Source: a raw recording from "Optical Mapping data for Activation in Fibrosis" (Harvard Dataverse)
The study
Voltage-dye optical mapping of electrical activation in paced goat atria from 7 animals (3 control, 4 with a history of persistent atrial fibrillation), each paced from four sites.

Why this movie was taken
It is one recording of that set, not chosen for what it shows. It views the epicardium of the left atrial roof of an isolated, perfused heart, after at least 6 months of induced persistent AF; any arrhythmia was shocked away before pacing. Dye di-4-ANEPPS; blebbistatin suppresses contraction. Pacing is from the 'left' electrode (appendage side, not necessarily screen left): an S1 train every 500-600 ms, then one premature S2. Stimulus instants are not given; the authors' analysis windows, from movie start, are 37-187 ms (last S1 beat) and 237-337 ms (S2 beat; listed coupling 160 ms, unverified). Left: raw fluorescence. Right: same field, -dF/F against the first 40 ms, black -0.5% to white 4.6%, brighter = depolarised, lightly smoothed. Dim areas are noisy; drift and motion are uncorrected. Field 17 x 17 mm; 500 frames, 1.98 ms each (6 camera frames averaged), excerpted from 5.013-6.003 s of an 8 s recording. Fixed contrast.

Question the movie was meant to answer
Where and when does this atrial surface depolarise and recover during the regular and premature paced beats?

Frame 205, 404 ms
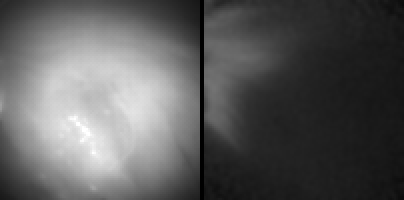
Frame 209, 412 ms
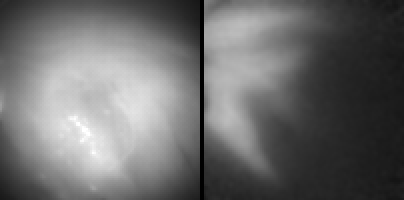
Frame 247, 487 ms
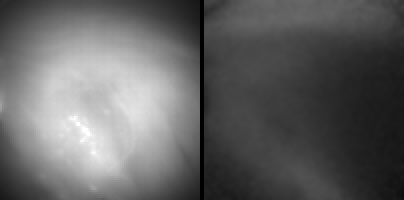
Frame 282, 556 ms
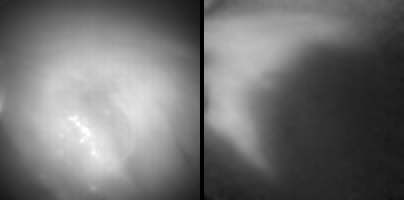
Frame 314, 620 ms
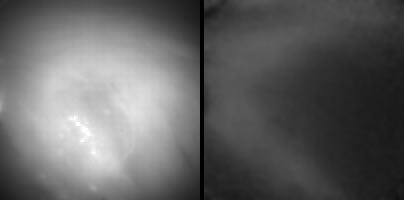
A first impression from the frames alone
Unlisted repetitive activity follows one S2, after the authors' analysis window. Frames: after S2 recovers, further waves appear at about 396-400, 519, 622, 741, 845 and 976 ms. The listed protocol has one S2 and the analysis window ends at 337 ms, so these beats lie outside what the movie was made to measure. Flank intervals shorten from about 160 to 145, 121 and 103 ms while conduction slows and the strands dissociate. Inference: S2 probably induced tachyarrhythmia by re-entry or triggered activity outside the field, so the clip captures the passage from paced rhythm toward fibrillation-like conduction. Cause and driver are not visible, and extra stimuli are not excluded.

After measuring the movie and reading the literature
One early beat, then a fast irregular run
In one of six recordings, the early paced beat in a goat heart with long-standing atrial fibrillation is followed by five fast beats and the start of a sixth: the first copies the paced route, and the later ones start elsewhere, slow down and split, but what drives them is not visible.

What cannot be tested comes first: there is no stimulus record, the source lies outside the field, and the clip stops at 988 ms. Cause, driver and duration are therefore inferred.

In this movie, 1 of 6 opened, the atrial roof does not rest after its premature beat. The left edge fires at 259 ms (S2), then 402, 548, 675, 784 and 887 ms; a band along the top fires again at 980 ms. Raw fluorescence shows the same beats, without duplicate frames or meaningful motion. None of five other movies shows a run: in blocks with strong signal, 0 have a late upstroke at 500-690 ms, against 206 of 231 here. Weak, scattered crossings in dimmer blocks are best read as noise.

The onset has two stages. The first unlisted beat is nearly the S2 map repeated, delayed by 144.7 ms within about 2 ms. From the next beat the top-left band leads, and tissue below a line near row 24 lags by 15, 31, 37 and 38 ms in 4 of 4 mapped waves, in both raw and processed halves; in the 3 waves before, the delay is within about 2 ms of zero. The line is local: it vanishes in columns 32-55 in the fifth wave. Conduction worsens, but not steadily: the top band slows to 0.3 m/s and partly recovers, and the slow fraction was lower in the first unlisted beat than in S2.

Two of the first reader's details fail. The 121 and 103 ms intervals are not in the flank, which last gives 133 and 147 ms. The 845 ms 'wave' is activity that reappears at about 824 ms beyond a gap in the sixth wave and runs down the flank; delay round a block or breakthrough would both do.

The likeliest explanation is arrhythmia induced by S2 (about 82%). The authors used one S2 and say S2 sometimes produced AF. Extra stimuli (about 14%) best fit the first unlisted beat, which looks paced, and fit the rest poorly. S1-S2 was the shortest of the six, 166 ms, but with one responder coupling cannot be separated from the heart. Slow S2 conduction is not enough: G19013 was slower and stayed in step.

The nearest paper opened, PMC13213602, found the first beat of all 84 induced arrhythmias at the pacing site, which agrees with the first unlisted beat. What is left as new is the optical order of events in one onset. Frame averaging cannot make delays of 7-19 frames, but depth averaging could contribute to the apparent split.

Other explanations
1) Extra left-electrode stimuli: about 14% for the run, about 25% for wave 3 alone. For: wave 3's map (0.90-0.93) and entry are the paced ones. Against: single-S2 protocol; 143 ms is below the listed 160 ms shortest capture, although a preceding short cycle shortens refractoriness; later waves lead from the top. Not excluded.
2) Triggered or focal source off-field: within the main explanation, about 30%. For: first extra beat from the pacing side, no circuit seen. Against: nothing decisive; no afterdepolarisation in view, but the source is not in view.
3) Spontaneous beats unrelated to S2: about 3%. The authors suspected a spontaneous AF start in one AF animal. Against: first beat only 143 ms after S2.
4) Artefact (motion, splicing, dF normalisation, smoothing): below 1% for the beats.
5) Depth: the optical signal averages through tissue thickness, so the split, the low amplitudes and the 824 ms re-emergence could be layers out of step or breakthrough. Untested; compatible with 1 or the main reading.

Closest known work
Nearest opened: PMC13213602 (opened in full): human AF patients, single extrastimuli; in 84 of 84 induced arrhythmias the first beat was at the pacing location. Same: first unlisted beat from the paced side. Differs: human, contact electrodes, right atrial appendage and Bachmann bundle pacing, later beats not mapped.
PMC8496790 (opened, source): same data; says S2 can result in AF and that slow regions expand with S2. Differs: no beat-by-beat onset.
PMC8658171 (opened, passages): longer block lines in Bachmann's bundle with inducible AF; sinus rhythm only; notes that rate-dependent lines were not tested.
PMC6214459 (opened, passages): optical onset of AF in aged rat atria by triggered beats under oxidative stress; no S2.
PMC7074567, PMC9390318 (not opened, abstracts): ectopic or extra beats increase delay and endo-epicardial asynchrony.
PMC4729779 (Angel 2015, the source's ref 16; not available): title suggests the closest precedent.
Left as new: only the optical beat-by-beat order of this onset, in one recording.

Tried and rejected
Could processing make it? The frames are a 6-frame average (1.98 ms), lightly smoothed, in an excerpt: delays of 15-38 ms are 7-19 frames and appear in the raw half, so averaging does not create them; but the excerpt hides the stimulus train and the end of the run, and depth averaging may create some of the apparent split. Frame duplication and motion: rejected. Flank as the fast region: rejected. 845 ms as a separate whole-field wave: rejected. Its smooth continuity with wave 6 along the direct path: also rejected (38 ms jump). Visible re-entrant circuit: not found in the maps, which says nothing about off-field circuits. Slow S2 conduction as a sufficient cause: G19013's S2 spread is 75 ms against 16 ms here, with no run. Activity above 935 ms is truncated and not interpreted.

